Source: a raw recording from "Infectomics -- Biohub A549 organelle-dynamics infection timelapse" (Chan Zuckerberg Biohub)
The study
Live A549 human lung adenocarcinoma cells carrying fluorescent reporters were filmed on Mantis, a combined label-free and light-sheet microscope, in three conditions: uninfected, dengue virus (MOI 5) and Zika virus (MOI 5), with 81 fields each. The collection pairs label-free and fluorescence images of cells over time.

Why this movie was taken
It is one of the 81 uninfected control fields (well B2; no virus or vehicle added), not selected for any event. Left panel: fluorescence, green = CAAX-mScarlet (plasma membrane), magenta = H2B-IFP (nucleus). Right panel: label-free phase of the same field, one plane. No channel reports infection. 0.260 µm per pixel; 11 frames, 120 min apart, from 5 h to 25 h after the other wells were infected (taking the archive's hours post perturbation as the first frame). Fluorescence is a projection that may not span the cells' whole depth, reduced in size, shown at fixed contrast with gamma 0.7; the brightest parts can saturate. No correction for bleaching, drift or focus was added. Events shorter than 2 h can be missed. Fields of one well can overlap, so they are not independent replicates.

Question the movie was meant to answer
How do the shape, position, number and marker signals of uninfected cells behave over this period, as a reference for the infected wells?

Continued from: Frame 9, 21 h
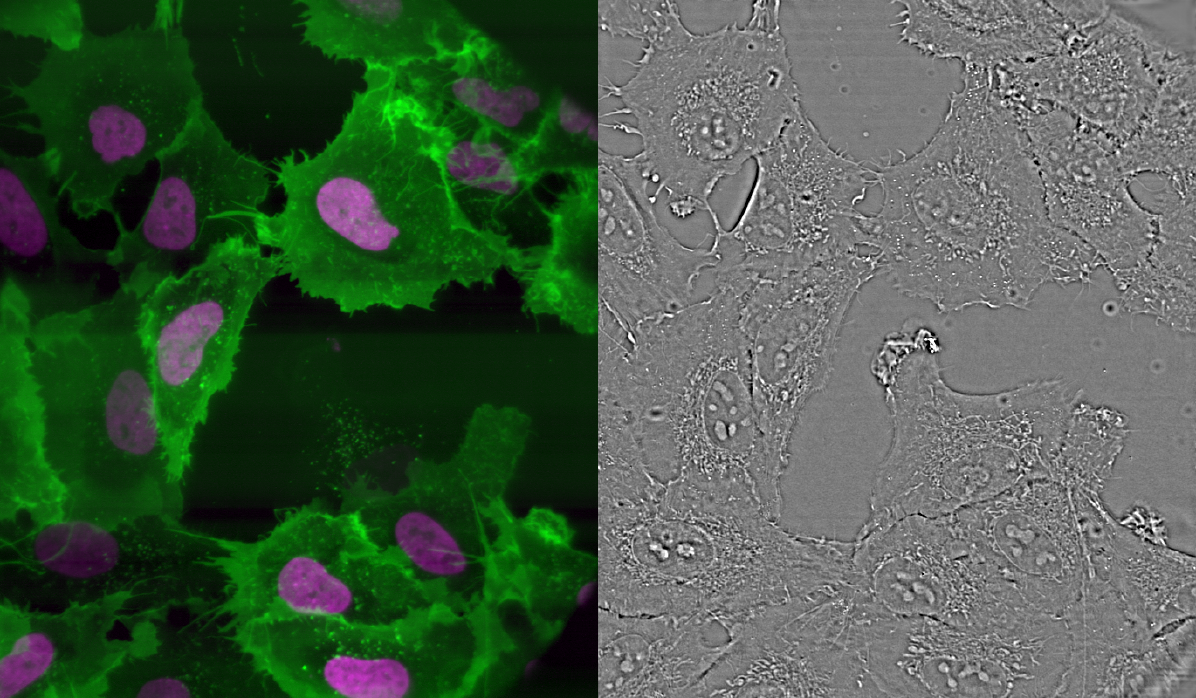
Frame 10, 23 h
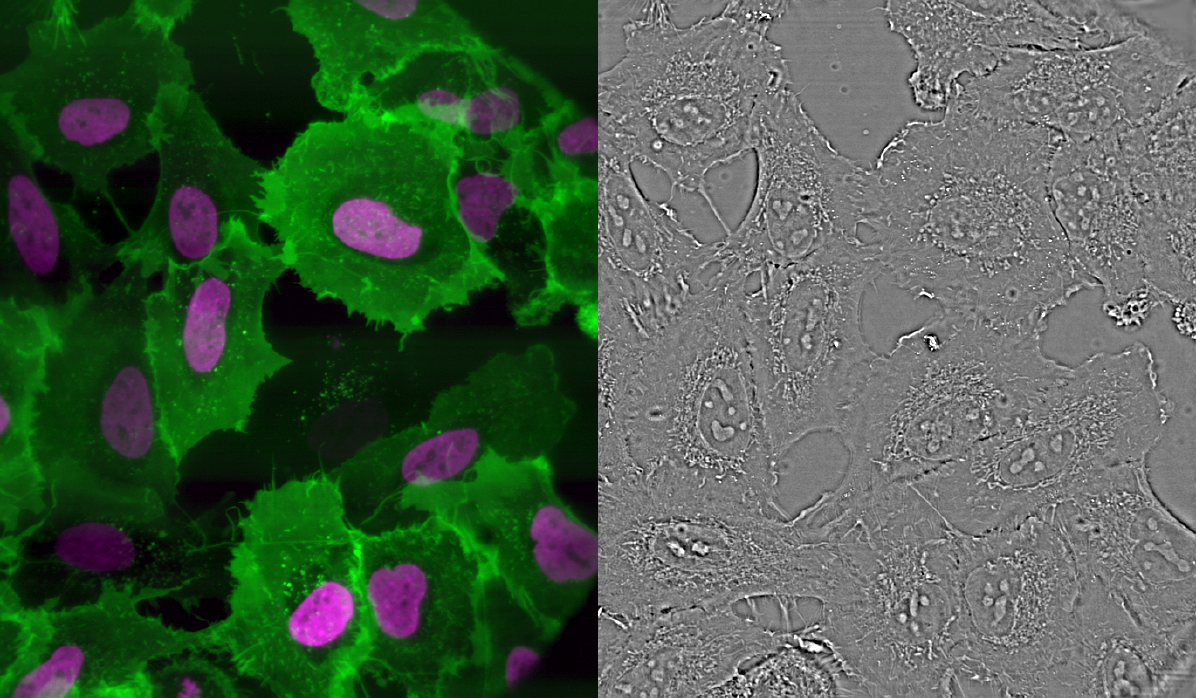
The open area is now being closed by cells entering it from several sides. The weakly labelled cell has spread, and in phase it meets the lobed-nucleus and bulge-nucleus cells with only pockets of bare substrate left between them. Beside it, the neighbour's blunt protrusion has broadened into a lamella and its nucleus has followed by about 23 µm, as in crawling where a gripping front is followed by the cell body.

The lobed-nucleus cell has gone from spindle to broad sheet within 2 h, so its stretching was reversible. The bulge-nucleus cell has lost its upward arm and become a fringed disc. To its right, the lower of the two probable daughter nuclei has become larger and smoother, as expected in early interphase. In place of the upper one are two touching bodies under CAAX-rich membrane, either its two lobes or that nucleus with a neighbour's.

Below, a strongly H2B-labelled cell has probably moved up beside its neighbour, forming a CAAX-rich border. At the upper left, the gap has widened, crossed by thin strands.

At the bottom edge, a cell is thick, granular and dark-bordered in phase, with a fringed CAAX rim around a small, bright H2B clump where a dim, diffuse nucleus lay at 21 h. This is probably a mitosis, but the field cuts off most of the chromosomes.

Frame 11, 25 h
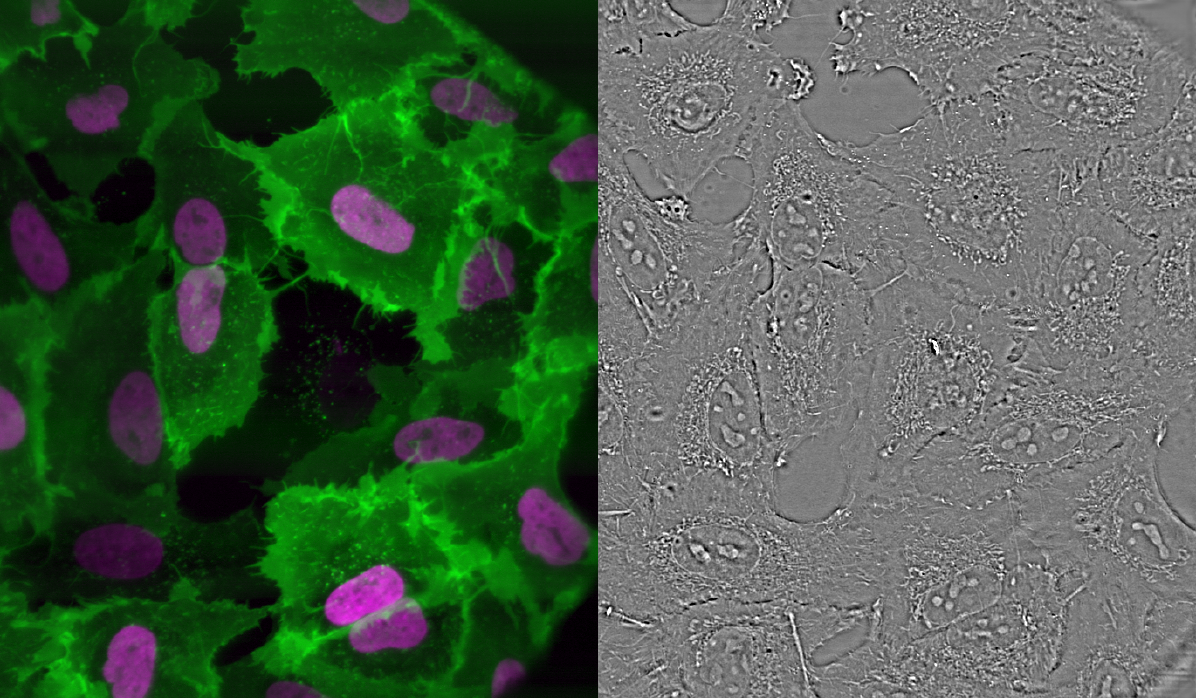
The cells have nearly completed a continuous sheet by spreading and crowding, and now cover about nine tenths of the field. In phase, the bare pocket below the bulge-nucleus cell has closed and the gap above that cell has shrunk. The bulge-nucleus cell has changed from a fringed disc to an angular shape, probably pulled by its new contacts. The weakly labelled cell has carried its nucleus about 12 µm further toward the bulge-nucleus cell, so that its CAAX puncta now lie beside the nucleus, while its neighbour has lost its broad lamella and turned its nucleus, showing that protrusion remains reversible.

Below, the strongly H2B-labelled cell has pushed against its neighbour until their nuclei touch. CAAX-rich membrane covers part of the neighbour's nucleus, so one cell probably overlaps the other.

The two touching nuclear bodies at upper right now look like one elongated nucleus of about 180 µm², close to the upper daughter nucleus of 21 h, favouring one lobed nucleus or a passing overlap over a binucleate state. The lower daughter lies further away, so the pair has separated. The clumped H2B at the bottom edge is gone; mitotic exit or departure remains possible.

Over 20 h, these uninfected cells moved and reshaped extensively, with one division caught in progress, further probable ones at the left edge, in the former bridging cell and at the bottom edge, and no confirmed death.

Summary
Uninfected A549 cells move by pushing out actin-driven protrusions, gripping the substrate and pulling on neighbours; CAAX and H2B report the resulting shapes and nuclear positions. At 5 h the cells formed a loose chain around bare substrate. From 7 to 11 h they crawled, exchanged contacts and left probable retraction fibres, while more cells came into view, mostly by migration. At 13 h one cell was in late anaphase or telophase, and its rounded halves had respread by 15 h; clumped H2B at the left edge at 13 h was probably a second mitosis. From 17 to 21 h the lobed-nucleus cell drew a cytoplasmic arm into a tether that was lost, then became a spindle; by 23 h it had spread again. A weakly labelled cell, visible at the bottom edge by 17 h, crossed into the open area by 21 h. Between 19 and 21 h the former bridging cell probably divided, and at 23 h a cell at the bottom edge was probably in mitosis. By 25 h cells entering from several sides had formed a nearly continuous sheet with a few bare pockets. Two-hour sampling leaves the forces and adhesion changes inferred.

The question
The movie answers partly. Shape and position are clear: over 20 h the cells repeatedly spread, narrowed and changed neighbours, and covered area in phase rose from about a third to about nine tenths of the field. Visible nuclei roughly doubled, from about 10 to just over 20, counting partial ones. One division was caught in progress (13 h) and three more are probable (left edge 13–15 h; bridging cell 19–21 h; bottom edge 23 h), so division supplied part of the gain and migration the rest; this is not a proliferation rate. No death was confirmed; the granular body at 5 h was probably the contracted end of a living cell. H2B was mostly diffuse and CAAX edge-rich, but both varied between cells. Uneven background, projection, saturation and no bleaching correction prevent a quantitative trend. One field cannot establish the range for controls or any effect of infection.

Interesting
1. A living cell with faint CAAX puncta and barely detectable H2B was clear in phase (17–25 h). It probably expresses both reporters weakly, through silencing or low integration. I am confident that it is alive, less so of the cause. Phase-based counts, a DNA dye and single-cell reporter mRNA measurement would test this.

2. The bilobed nucleus (15 h) became bean-shaped in a spindle-shaped cell (21 h) and a smoother oval once the cell spread (23 h). Nuclear irregularity may partly reflect reversible mechanical deformation. Confidence is moderate. The touching nuclear bodies at upper right at 23 h should not be linked with the pair seen from 5 to 11 h: they lie where the bridging cell's upper daughter nucleus was. Faster 3D imaging with a lamin marker, with and without myosin inhibition, would help.

3. CAAX-rich membrane repeatedly covered neighbouring nuclei (5, 11 and 25 h), suggesting that cells crawl over or under one another. This could mean weak contact inhibition and would confuse segmentation. Confidence is moderate because projection hides depth. Full-depth stacks of differently coloured mixed cells, with E-cadherin staining, would test it.

